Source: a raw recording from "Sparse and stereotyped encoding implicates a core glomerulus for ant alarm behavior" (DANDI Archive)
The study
The authors image odour-evoked calcium responses in the antennal lobe, the brain's first smell centre, of living clonal raider ants (Ooceraea biroi), using alarm pheromones, general odorants and a paraffin oil control. They ask how alarm pheromones are represented across glomeruli and how alike this is between individuals.

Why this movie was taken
It is one of many recordings, in the unilateral alarm pheromone set, and was not chosen for what it shows. A worker 97-104 days into adulthood expresses GCaMP6s in olfactory sensory neurons (ObirOrco-QF2, 15xQUAS-GCaMP6s); their axons end in glomeruli, which brighten as calcium rises. 3% 4-methyl-3-hexanol, an alarm pheromone, is given from 2.3 to 7.3 s. Right lobe, up lateral, right anterior (may be rotated or mirrored). Left panel: fluorescence, fixed contrast, dim planes brightened. Right panel: rise over the first two volumes, black 0% or less to white +233%; falls are not shown. 40 two-photon volumes, about 1.2 s apart, 0 to 47.18 s; 0.385 µm per pixel. Each frame is a maximum projection of 8 of 33 planes (35-140 µm deep), so depth is lost. Sideways movement was corrected per plane; depth drift and bleaching were not, and movement can cause speckle, patches or bright edges on the right.

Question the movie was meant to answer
Does fluorescence in the antennal lobe change around the odour, and if so where, when and for how long?

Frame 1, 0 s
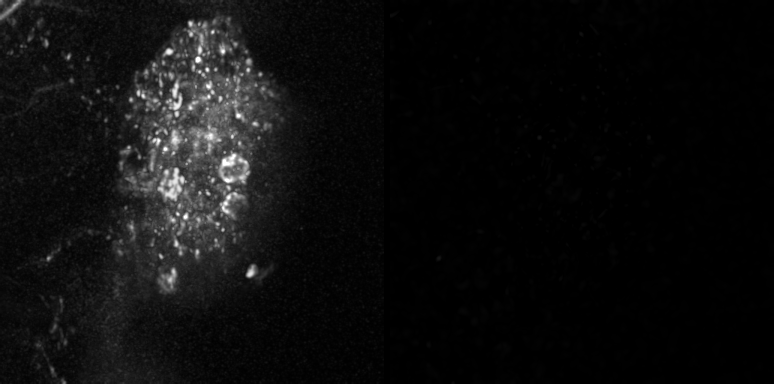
The right antennal lobe is at rest before the odour, with its sensory axon terminals visible through baseline GCaMP6s fluorescence. Olfactory sensory neurons in the antenna send these axons into the lobe, where terminals of neurons expressing the same receptor generally converge on one glomerulus. There they synapse onto projection neurons, which carry the signal to higher brain centres, and onto local neurons, which shape it. When an odorant opens receptor-Orco channels, the neurons fire, calcium enters their terminals and GCaMP6s brightens, so the movie reports sensory input rather than projection neuron output.

In this projection the lobe is a dense neuropil packed with bright puncta, probably axonal varicosities, though some could be autofluorescent or aggregated material in this old worker. Two rounded, rimmed structures near its anterior edge, one more medial than the other, look like individual glomeruli; their brightness may reflect dense labelling or resting calcium and does not show that they are responding. The rise map is nearly empty, as expected because this volume forms part of its own baseline.

From 2.3 s, 4-methyl-3-hexanol will test which glomeruli this alarm pheromone recruits. Ants have hundreds of glomeruli, so the input could be confined to a few or spread widely, and could end with the odour or outlast it.

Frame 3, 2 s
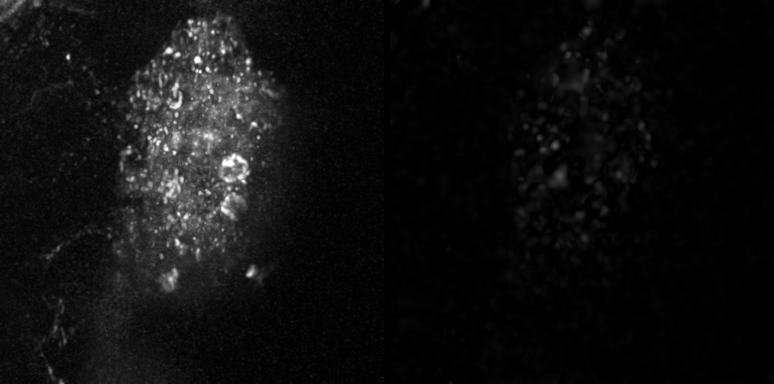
The lobe has probably moved in depth just as the odour begins, so this volume does not yet show a clear calcium response. Many small spots rise weakly across the whole neuropil, yet the resting anatomy changes with them: a cluster of puncta in the posterior-medial part dims and loses its outline, and the more medial of the two rimmed glomeruli fills in. Calcium entry should brighten terminals in place and leave their pattern intact, whereas tissue sliding through the imaging planes brings some varicosities into view and takes others out. The first two volumes kept nearly the same pattern, so the shift is abrupt. In a living ant, muscle contraction or haemolymph pumping could cause it, but whether the odour provoked it is unknown.

Slightly larger, smoother patches near the dimming cluster and in the lateral lobe could include early sensory input. A genuine response should persist within glomerulus-sized areas as the pheromone continues.

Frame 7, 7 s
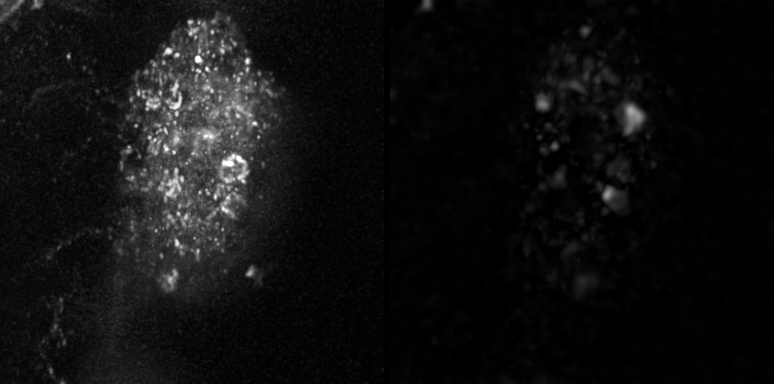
Sensory neurons tuned to 4-methyl-3-hexanol are now driving a small, separate set of glomeruli, late in the pulse. The first rises appear at about 6 s: a compact posterior-lateral patch and a small site beside the more medial rimmed glomerulus each gain nearly 40%, while the anterior-lateral lobe brightens only faintly. By 7 s all three stand out clearly, the small site now with a dimmer rise over the more medial rimmed glomerulus itself, and a patch at the medial edge rises weakly. These smooth, glomerulus-sized rises fit calcium entering converged terminals, while most of the neuropil, including the other rimmed glomerulus, barely changes, so input looks sparse in these planes.

The delay of nearly 4 s probably includes odour travel to the antenna. The posterior-lateral site is nearer its full response at this stage than the anterior-lateral one, perhaps because their receptors differ in sensitivity.

The earlier speckle faded by 5 s and partly returned at 6 s, so the weakest 6 s rises could include tissue movement, but the main patches keep growing as the speckle holds steady. The patch near the dimming cluster waxed and waned with the speckle, so it was probably movement rather than early input. Persistence after the odour ends will test the new patches.

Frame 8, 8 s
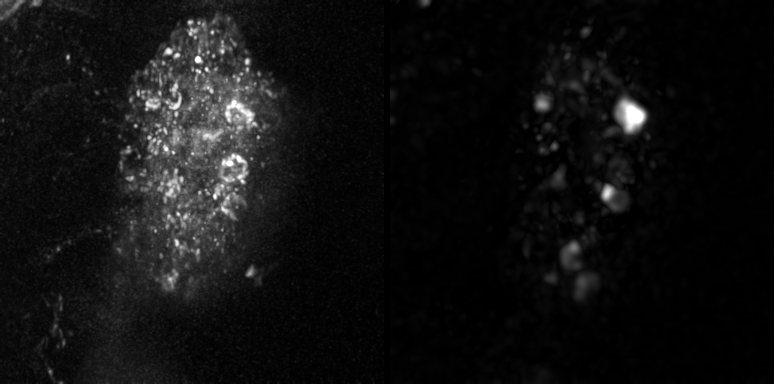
Sensory input is still building about a second after the odour ended, and it now reaches more glomeruli. The anterior-lateral glomerulus leads, passing the top of the map's range (+233%), and its terminals now stand out as a bright ring in the fluorescence itself. In honeybees, sensory axon branches lie mainly in the outer region of each glomerulus (PMC4148592), so this ring is probably a shell of calcium-loaded terminals.

The patch over the more medial rimmed glomerulus strengthens mainly in its posterior-lateral corner, which may be a separate glomerulus overlapping in projection. Medially, a curved patch newly appears and the spot at the edge strengthens, while the posterior-lateral patch still rises, by about a quarter, well behind the anterior-lateral glomerulus, which more than doubles. The surrounding puncta barely change, so tissue movement is an unlikely cause.

The continued rise may reflect lingering odour, sustained receptor firing or GCaMP6s's slow kinetics. Staggered timing suggests neuron types with different sensitivities, though sequential plane scanning could add some offset.

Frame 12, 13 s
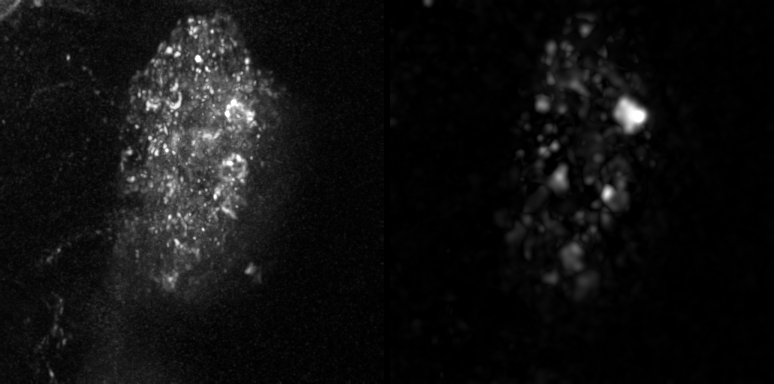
Sensory input has passed its peak but clearly outlasts the pheromone. The anterior-lateral glomerulus has its largest area beyond the map's range at about 10-11 s, then partly recedes, with its anterior corner strongest at 13 s. The small, intense patch by the more medial rimmed glomerulus also eases after 11 s, while the posterior-lateral patch and medial-edge spot fade. Terminals remain loaded almost 6 s after the odour ended. In other neurons GCaMP6s usually decays within a few seconds, so lingering odour or continued firing probably adds to the indicator's slow decay.

The same glomeruli stay active in place, supporting a sparse response rather than spreading recruitment. From about 11 s, weak spots return across the neuropil and a central patch strengthens, while a ring of posterior puncta loses its outline. This resembles the earlier depth shift, so these late rises are probably movement, which may also distort the apparent declines.

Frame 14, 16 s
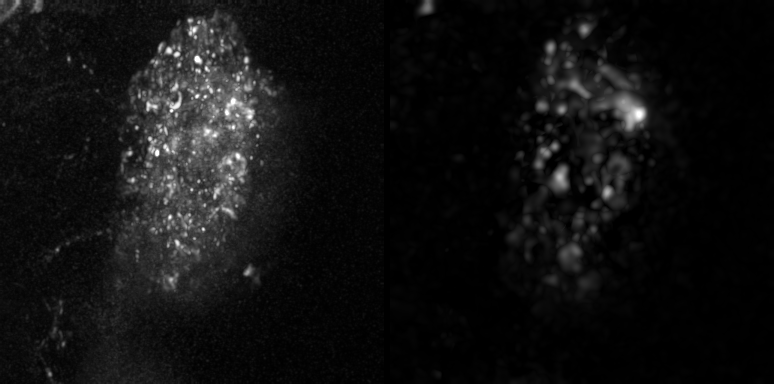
Calcium is now clearing from the sensory terminals, to a similar degree at most responding sites. By 16 s, almost 9 s after the odour ended, fluorescence at the anterior-lateral glomerulus, the posterior-lateral patch, the medial-edge spot and the small patch beside the more medial rimmed glomerulus has lost about half of its peak increase, while the curved medial patch holds more of its signal. The anterior-lateral glomerulus has dropped mostly below the map's ceiling, and its bright ring has faded back toward the surrounding puncta. This shared decline suggests that receptor neuron firing is subsiding, leaving pumps and exchangers to clear calcium while GCaMP6s unbinds. The anterior-lateral glomerulus's anterior corner stays strongest, perhaps as a more heavily loaded part of the shell or a neighbouring glomerulus overlapping in projection.

Tissue movement probably exaggerates this loss. Elongated bands strengthen lateral and posterior to that glomerulus, the more lateral rimmed glomerulus gains a ring-shaped rise as its outline softens in the fluorescence, and a structure outside the lobe brightens too. The bands could be axon bundles, but new axonal activity is unlikely as the terminals fade, so they more probably moved into view.

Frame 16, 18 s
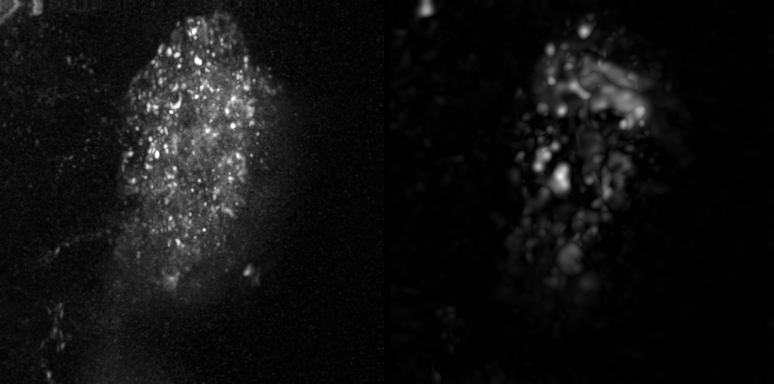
Calcium keeps falling in the terminals that responded most strongly, nearly 11 s after the odour ended, though tissue movement now takes part in the fall. The anterior corner of the anterior-lateral glomerulus, its last strongly loaded part, loses over a third of its rise in one volume at 17 s and then dims more slowly, and the small patch beside the more medial rimmed glomerulus fades toward its surroundings. Both sites weaken in place, as expected if receptor firing has largely subsided and calcium is being cleared, but so abrupt a first step suggests that part of the responding tissue also left these planes.

The lobe is indeed still drifting in depth, so these frames cannot give a clean decay rate. The anterior-lateral signal breaks into a broad, uneven area with small spots at its edge, while bands lateral and posterior to it widen and the structure outside the lobe brightens further. The more lateral rimmed glomerulus also loses definition in the fluorescence. The central patch and nearby posterior spots strengthen clearly, and the central patch now exceeds the anterior-lateral glomerulus. A delayed input there is possible, but it lies over a cluster of puncta whose resting outline is being lost, so movement is more likely than new recruitment.

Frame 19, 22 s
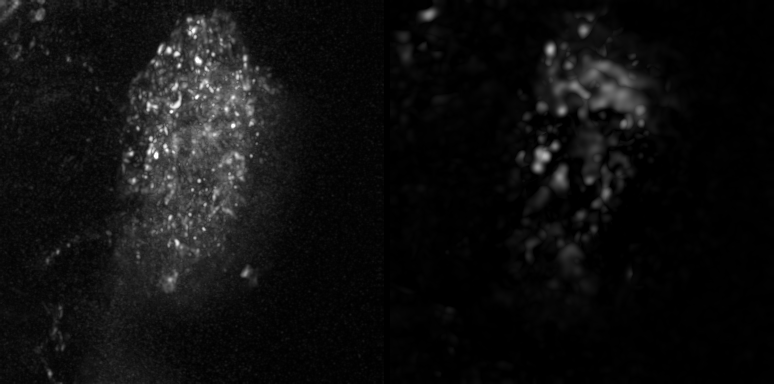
The anterior-lateral glomerulus still carries a raised signal almost 15 s after the odour ended, but its latest fall cannot be read as calcium clearance alone. From 18 to 21 s it declines only slowly, as expected of terminals with little new receptor firing, and its anterior corner barely stands out from the broad, weak rise around it. At 22 s it then loses about a third of the remaining rise in a single volume.

The central patch does the same more strongly: it strengthens until 21 s, then loses more than half of its rise at 22 s. GCaMP6s normally decays too slowly for so sharp a fall, and the structure outside the lobe changes shape in the same volume, while several weak spots across the lobe also fade. A sudden depth shift therefore explains both falls best, which weakens the idea of a delayed input to the central patch. Nearby posterior spots and the lateral bands persist with lesser dimming, and the rimmed glomeruli have not regained their outlines, so the lobe has not simply returned to its starting position.

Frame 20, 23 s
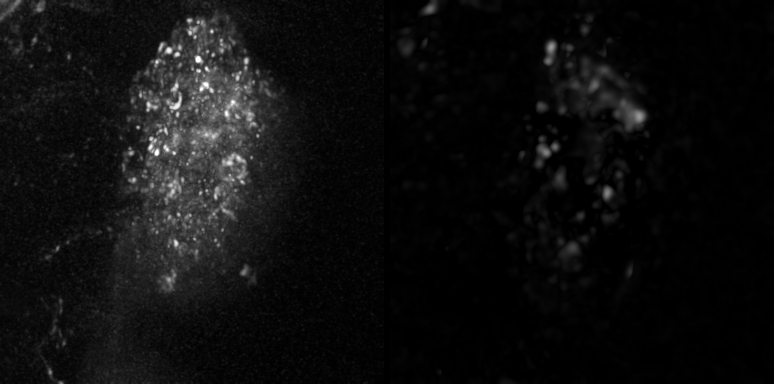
The anterior-lateral glomerulus still holds raised calcium in its terminals almost 16 s after the odour ended. In a single volume, the broad, banded rise around it collapses to a compact patch, brightest at its anterior corner, where the signal was strongest during the decline. A smaller spot also brightens medially, probably the patch beside the more medial rimmed glomerulus.

Renewed receptor firing is possible, but tissue movement explains more. A rimmed glomerulus near the lobe's anterior edge sharply regains its outline as the lateral bands and many weak spots dim, so the lobe has probably shifted back toward its starting depth, bringing the responding terminals back into view. Persistent posterior spots show that the return is incomplete.

The anterior corner is back near its level of 17 s, so part of the fade since then was displacement rather than clearance. The residual rise is less than half of its peak, so calcium has probably fallen too, but slowly, perhaps through lingering odour or sustained firing.

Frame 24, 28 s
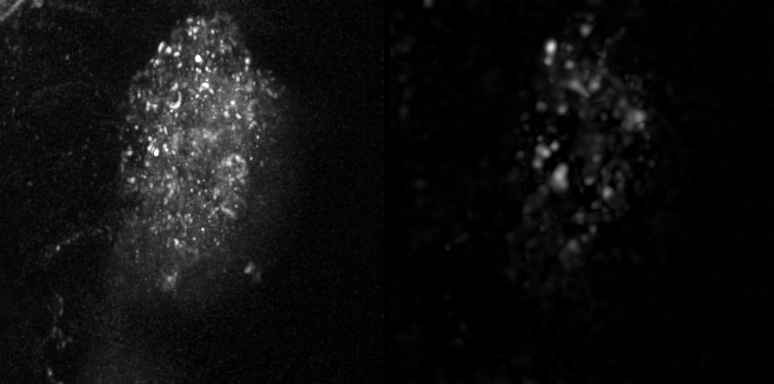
The glomeruli that responded to the pheromone are probably still clearing calcium about 21 s after the odour ended, though drift again obscures how fast. The anterior-lateral glomerulus keeps a compact raised patch through 25 s, then dims. By 28 s its posterior half has faded and small round spots edge what remains. The patch beside the more medial rimmed glomerulus weakens only slightly. Signal that lasts this long in the same place still fits lingering odour or slow recovery of the receptor neurons better than a brief burst of firing.

Elsewhere, a patch just medial to the persistent posterior spots, probably the earlier central patch, doubles in a single volume at 27 s and then holds. That step is abrupt and late, and the puncta cluster beneath it loses its outline as a lateral band sharpens, fine spots multiply across the neuropil and curved edges appear around the rimmed glomerulus, so movement in depth is more likely than late sensory input.

The largest rise in the map is now a compact spot at the lobe's posterior-lateral margin, lateral to the patch that responded to the odour. It has crept up since about 8 s and matches a bright punctum that appears beside an older one, so it is more probably a lasting displacement there than an evoked response. No new glomerulus can be confidently called active.

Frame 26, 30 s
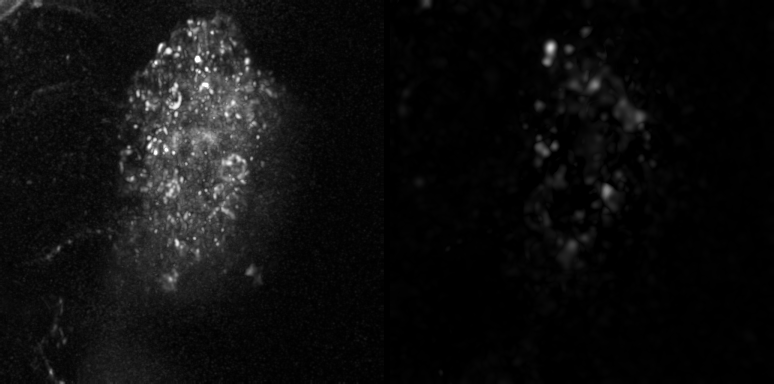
The two most responsive glomeruli still hold some raised calcium in their terminals almost 23 s after the odour ended, as the lobe probably slides back toward its starting depth. The central patch that had strengthened to 28 s loses most of its rise over two volumes. The lateral band and many fine spots fade with it, while a ring of posterior puncta regains its separate outline in the fluorescence. That shared reversal argues against late sensory input to the central patch.

Meanwhile, the small patch beside the more medial rimmed glomerulus brightens at 29 s and stays visible. The anterior-lateral glomerulus dims overall, but its posterior half partly refills. Both probably came back into view rather than being driven again, so their fading by 28 s was partly drift. Their persistence near the baseline depth supports slow recovery of these receptor neurons or lingering odour, although incomplete realignment could still contribute.

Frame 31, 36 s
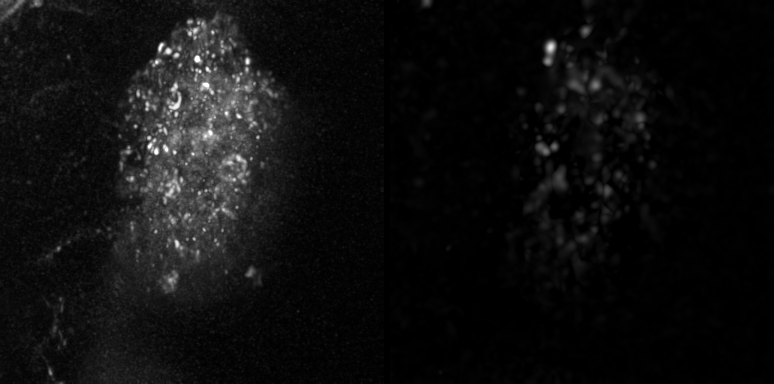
The responding terminals show less raised calcium almost 29 s after the odour ended, but another tissue movement probably accounts for much of the change. The anterior-lateral glomerulus keeps its compact patch to 33 s. At 34 s it breaks into weak spots, leaving mainly a small point at its anterior corner, while the patch beside the more medial rimmed glomerulus also dims sharply. That abruptness suits a depth shift better than gradual calcium clearance: lateral bands and fine speckle strengthen together, and the rimmed outline softens.

The central patch rises again from 33 s, peaks around 34-35 s and fades by 36 s. Its earlier peaks were near 21 and 28 s, so it recurs without new odour, which suggests repeated body movement, perhaps muscle contraction or haemolymph pumping, rather than late sensory input. Neither responding patch recovers as it fades at 36 s, so calcium may also have fallen, but speckle remains and realignment is incomplete. The posterior spots swell and shrink with the central patch, as displaced puncta should. The compact spot at the posterior-lateral margin stays strong and nearly steady, so it is not decaying like the evoked responses and probably reflects a lasting change in position there.

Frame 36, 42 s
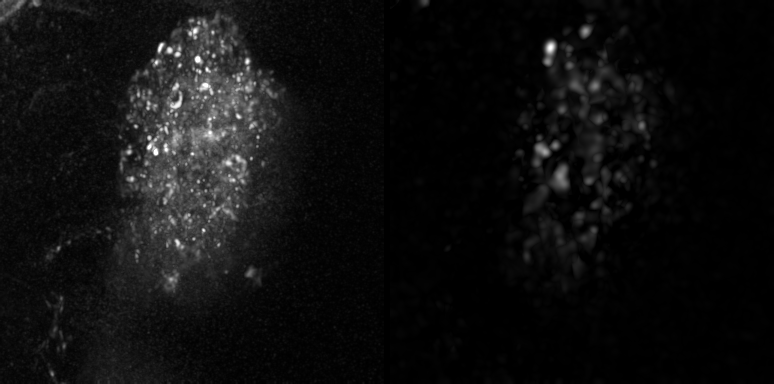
The pheromone-evoked calcium signal has largely gone from these planes almost 35 s after the odour ended, and what still varies is mostly tissue movement. The anterior-lateral glomerulus shows a weak, diffuse patch at 38 s that breaks up by the next volume, leaving small spots. That is too brief and faint to count as renewed receptor firing, though residual calcium in its terminals cannot be excluded. The site beside the more medial rimmed glomerulus shows only small spots and no sustained rise.

The central patch strengthens at 39 s, drops at 40 s and rises again by 42 s, while speckle across the neuropil follows the same course and the rimmed glomerulus softens in the fluorescence. GCaMP6s in one glomerulus would not pull the whole lobe with it, so this is probably movement in depth. With these peaks less than 4 s apart, against 6-7 s before, the motion looks repeated but irregular. The bright spot at the posterior-lateral margin sways only slightly with these movements, which fits a lasting displacement better than passing in and out of the imaged planes.

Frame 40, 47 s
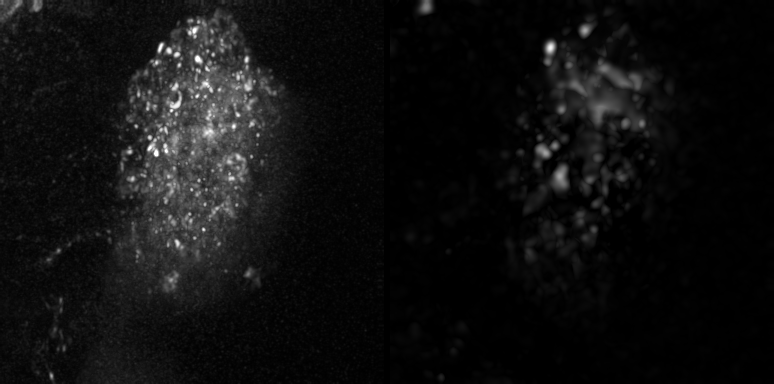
The lobe has probably shifted in depth again as the recording ends, rather than the sensory neurons firing anew almost 40 s after the odour. The central patch dims at 44 s and returns by 46 s. A broad, weak rise then spreads across the anterior-lateral lobe from 46 to 47 s, flanked by the elongated bands seen at 16-22 s. The structure outside the lobe, which cannot be glomerular input, brightens with it, while some anterior-lateral puncta fade in the fluorescence. Spontaneous firing or residual calcium could add to this rise, but it lacks the compact, intense form of the evoked response. The bands' return without new odour strengthens the view that much of the 16-22 s signal was displaced tissue.

Overall, the alarm pheromone most clearly drove a few glomeruli, especially the anterior-lateral one, late in the pulse, peaking about 2.5-3.5 s after it ended. The response outlasted the odour, but movement hides exactly when it ended.

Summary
Olfactory sensory neurons carry antennal odour signals to glomeruli, where axons expressing the same receptor generally converge. Calcium entering their terminals brightens GCaMP6s, so the movie reports sensory input to the lobe. At 0 s the lobe was at rest. An abrupt depth shift near odour onset produced weak speckle at 2 s without a clear response. At about 6 s a posterior-lateral patch and a small site beside the more medial rimmed glomerulus began to rise, with a fainter rise in the anterior-lateral lobe. At 7 s the anterior-lateral glomerulus stood out, and medial patches were evident by 8 s. The anterior-lateral response passed +233% and was largest at about 10-11 s, after the odour ended at 7.3 s; by 16 s most sites had lost about half of their gain. Compact residual patches reappeared at 23 s and were still visible at 30 s, probably as the lobe slid back toward its starting depth. By 38-42 s little evoked signal remained. The broad bands at 16-22 s and 46-47 s, the recurring central patch and probably the lasting posterior-lateral margin spot were displaced tissue.

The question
The movie answers this partly. Fluorescence clearly rises around the odour, in a few compact areas: strongest in the anterior-lateral glomerulus, then beside the more medial rimmed glomerulus, with weaker posterior-lateral and medial sites. The frames at 6-13 s show this best, especially 8 s, when most of the neuropil barely changes. The main rises begin about 4-5 s after odour onset and peak about 2.5-3.5 s after its end. The 23 and 30 s frames suggest raised calcium lasting at least 23 s after the odour, but depth drift prevents a reliable end time or decay rate. A second trial of this pheromone in the same ant gave the same sites, order and slow decline, without the lasting posterior-lateral margin spot. 6-methyl-5-hepten-2-one did not drive the anterior-lateral, small or posterior-lateral sites there, so a puff of air alone is unlikely to explain them. The paraffin oil control was not seen. Related recordings also found only a few glomeruli responding to two similar alarm pheromones (PMC11265976).

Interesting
1. The anterior-lateral glomerulus is inconspicuous at rest but becomes a bright ring at 8 s, while the brightest rimmed glomerulus barely responds, although 6-methyl-5-hepten-2-one brightened it in this ant. The ring could be a shell of loaded terminals, since honeybee sensory axons branch mainly in the outer glomerulus (PMC4148592); low baseline also inflates fractional change. I am moderately confident in the ring. Single-plane imaging with a structural marker and synaptic staining would test it.

2. The posterior-lateral site and the small site are clear by 6 s, when the anterior-lateral glomerulus has reached only about a tenth of its eventual rise, yet both stay weaker. Receptor types may differ in sensitivity or kinetics. My confidence is moderate that the order is real, because the second trial repeated it, and low about its cause, given 1.2 s sampling. Faster imaging across concentrations, with odour arrival measured, would test it.

3. The compact signal at 23 and 30 s suggests slow recovery, which could prolong alarm input. I am fairly confident that it persists, because the second trial shows it without so abrupt a rebound, but not why. Measuring odour clearance, recording from antennal neurons and imaging with a calcium-insensitive reference dye would separate lingering odour, sustained firing and movement.

